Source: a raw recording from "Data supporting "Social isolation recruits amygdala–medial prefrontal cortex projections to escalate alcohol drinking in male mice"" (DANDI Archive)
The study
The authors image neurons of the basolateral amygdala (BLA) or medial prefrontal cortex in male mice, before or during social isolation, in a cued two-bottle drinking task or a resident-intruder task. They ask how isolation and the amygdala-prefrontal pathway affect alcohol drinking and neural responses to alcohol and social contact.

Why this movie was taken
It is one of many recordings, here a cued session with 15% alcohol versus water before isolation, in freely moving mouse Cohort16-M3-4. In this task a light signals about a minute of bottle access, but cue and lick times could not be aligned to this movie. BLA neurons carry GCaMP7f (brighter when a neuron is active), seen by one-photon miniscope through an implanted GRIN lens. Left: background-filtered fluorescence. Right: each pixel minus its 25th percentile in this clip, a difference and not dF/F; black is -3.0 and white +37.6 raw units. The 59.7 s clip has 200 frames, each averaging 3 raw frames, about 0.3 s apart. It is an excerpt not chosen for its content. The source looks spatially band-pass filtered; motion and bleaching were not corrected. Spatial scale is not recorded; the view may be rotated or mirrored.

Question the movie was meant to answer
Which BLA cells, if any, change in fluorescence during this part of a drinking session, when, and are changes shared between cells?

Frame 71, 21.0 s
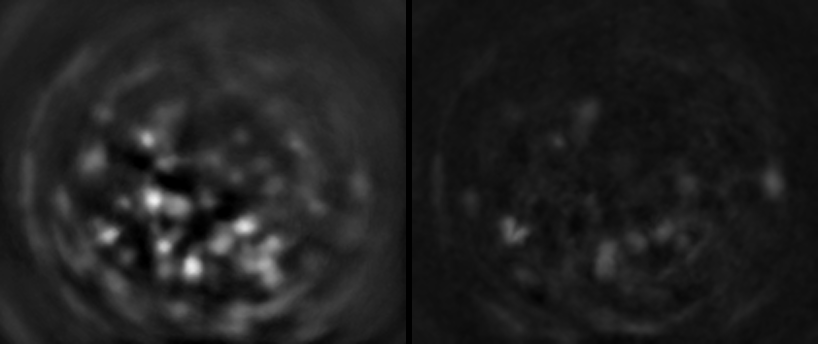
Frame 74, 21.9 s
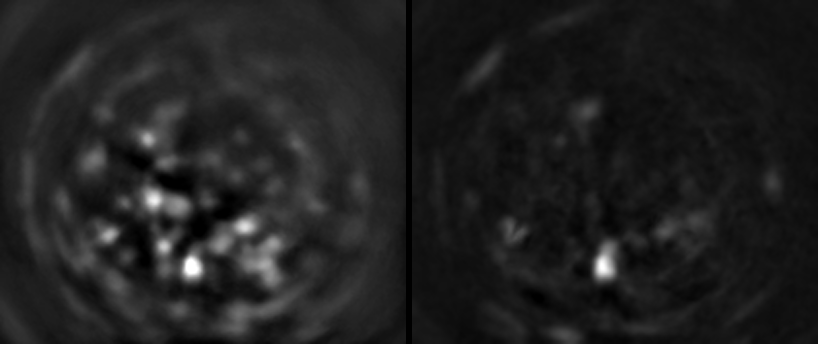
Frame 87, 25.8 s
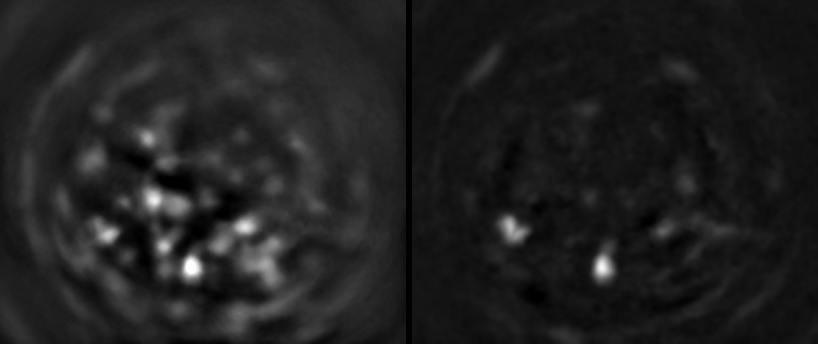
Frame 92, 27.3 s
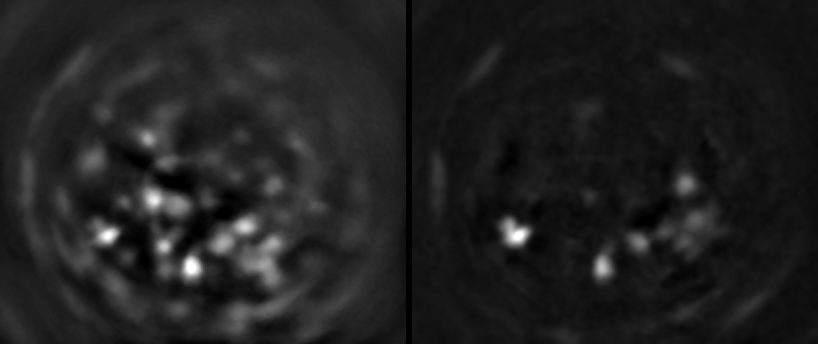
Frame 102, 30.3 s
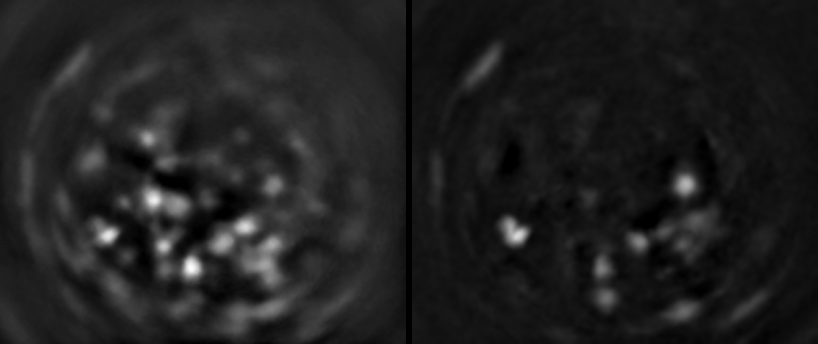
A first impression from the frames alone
The extension brightens in the lower-cluster neuron's burst near 21 s but not in its stronger burst near 42 s. Seen: from 21.0 to about 28 s the soma carries a distinct tail, which at 21.0 s is comparable in brightness to the soma. From 41.4 to 49 s the same soma is brighter and longer active, yet it stays compact with no tail. If the tail were just blur, or a process passively filled by somatic spikes, the larger burst should show it more. Inference: it is either a separate adjacent cell recruited only by the shared event, or a dendrite with input-dependent calcium. The second option would mean two bursts of one neuron were driven in different ways.

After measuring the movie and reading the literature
A neuron's extra 'tail' is probably a neighbour
A bright 'tail' beside one amygdala neuron appears in one of its bursts and not in the next, stronger one, but it also lights up once on its own, so it is more likely an overlapping neighbour than part of that neuron, although this movie cannot prove it.

Whether the tail connects to the neuron cannot be tested in this movie: that needs two-photon imaging, or the rest of the session. What follows rests on one cell, two soma onsets and two tail events.

The first reader saw a neuron grow a tail in its burst near 21 s and stay compact in a stronger one near 42 s. The pixels bear this out. With a soma shape taken from the clip's opening burst, so independent of both tested bursts, the tail is 0.44 of the soma at frames 71-73 and slightly below zero through frame 147. A proportional tail would have been about 28-30 raw units in the second burst. The filter's dark surround is 5-10% of the soma and cannot hide that. Global movement is negligible. The apparent equality of tail and soma at 21.0 s is a baseline effect; the tail's rise was under half.

Could the processing have made it? The band-pass filter rounds shapes, so 'compact' is weak evidence, and percentile subtraction altered relative brightness at onset. Averaging three raw frames hides order within 0.3 s. The one-photon image projects depth, which is how two cells can look joined. Excerpting leaves only two onsets. None of these explains a tail in one burst only.

The reader offered an adjacent cell or an input-driven dendrite. I favour a separate source, about 75%. The main reason is a small second tail event at 44.1 s, three seconds after the soma fired: over three times the largest null step, in the same place as the first (footprint r 0.53-0.81), with no step at four unclipped soma-flank points. The tail also peaks earlier and fades faster, and what remains after soma subtraction is about soma-sized.

Several measurements go the other way. Within the 21 s event the soma tracks the tail at r 0.91, and only 2 of 17 co-rising sites do better. The distant patch that matched best (r 0.95) was chosen after the fact and barely moves at 44.1 s. Onsets at 21 s fall within a frame, and the 44.1 s image is more drawn-out. Scattered steps elsewhere at 44.1 s (7 of 558 grid points) leave a slight tilt possible. A dendrite therefore keeps about 17%.

So the non-proportional tail is seen; its identity, and the idea that two bursts of one neuron were driven differently, are untested. Of six flagged cells inspected elsewhere, one, in prefrontal cortex, clearly shows a neighbour active in one burst only. The source paper's passages do not discuss this. CNMF-E (PMC5871355, opened) was built for such overlap, so what is left as new is only this example.

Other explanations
1. Dendrite of the same neuron with input-dependent calcium, about 17%. For: touching, onset within 0.3 s, r 0.91 within the event, faster decay as a thin process could show, drawn-out 44.1 s image. Against: cell-sized residual, and the 44.1 s event without soma onset; but independent dendritic events exist in principle, so this does not exclude it.
2. Passive filling, blur or a tail masked by the surround, <2%. A proportional tail in burst 2 would be about 0.44 x 63-69, roughly 28-30 raw units; measured below zero at frames 142-147, while the same measurement finds the tail in burst 1. Surround is only about 5-10% of soma.
3. Movement, tilt or focus change, about 5%. Against: flat registration and no paired bright-dark shift at 21 s. For: edge streaks appear at 21 s, a 0.1 px jitter occurs near frame 147, and away from the soma 4 of 558 grid points step by >=3 and 3 of 558 by <=-3 at 44.1 s. Axial tilt is not testable.
4. Display scaling: explains only the exaggerated tail at 21.0 s.

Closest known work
Nearest: PMC5871355 (opened, passages), CNMF-E. Same: it treats strongly overlapping sources in one-photon microendoscope movies and demixes overlapping neurons with their own activity; it also mentions dendrite or axon segments in plane. Differs: a method; not BLA drinking sessions. What is left as new: only this one example.
PMC6338468 (opened, passages): field-wide synchronous neuropil with dynamics distinct from somata, striatal cholinergic cells. Differs: diffuse, not a compact blob.
PMC6974354 (opened, passages): about 40% of V1 layer 5 somatic events attenuate toward the tuft, while almost all tuft events are seen in the soma. Closest to the dendrite rival; differs in region, cell type and two-photon resolution.
PMC8815790 (opening only): neighbouring sources contaminate traces.
PMC13735391 (opening only): local synchrony of BLA calcium activity, primarily under urethane.

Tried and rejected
Surround masking; movement and repeated frames; clipping; circular template from burst 2, replaced by a clip-start template with the same result; two different somata in the two bursts, no evidence as centroids agree within about 1.5 px once the tail fades. Correlation with distant sites was downgraded after it failed for 15 of 17 sites within the event. Decay constants are rough: the soma fit for burst 1 was unusable (28.5 s, large negative offset), and the fitted window differs between sources. Screen counts are not used as a rate. Six literature queries.

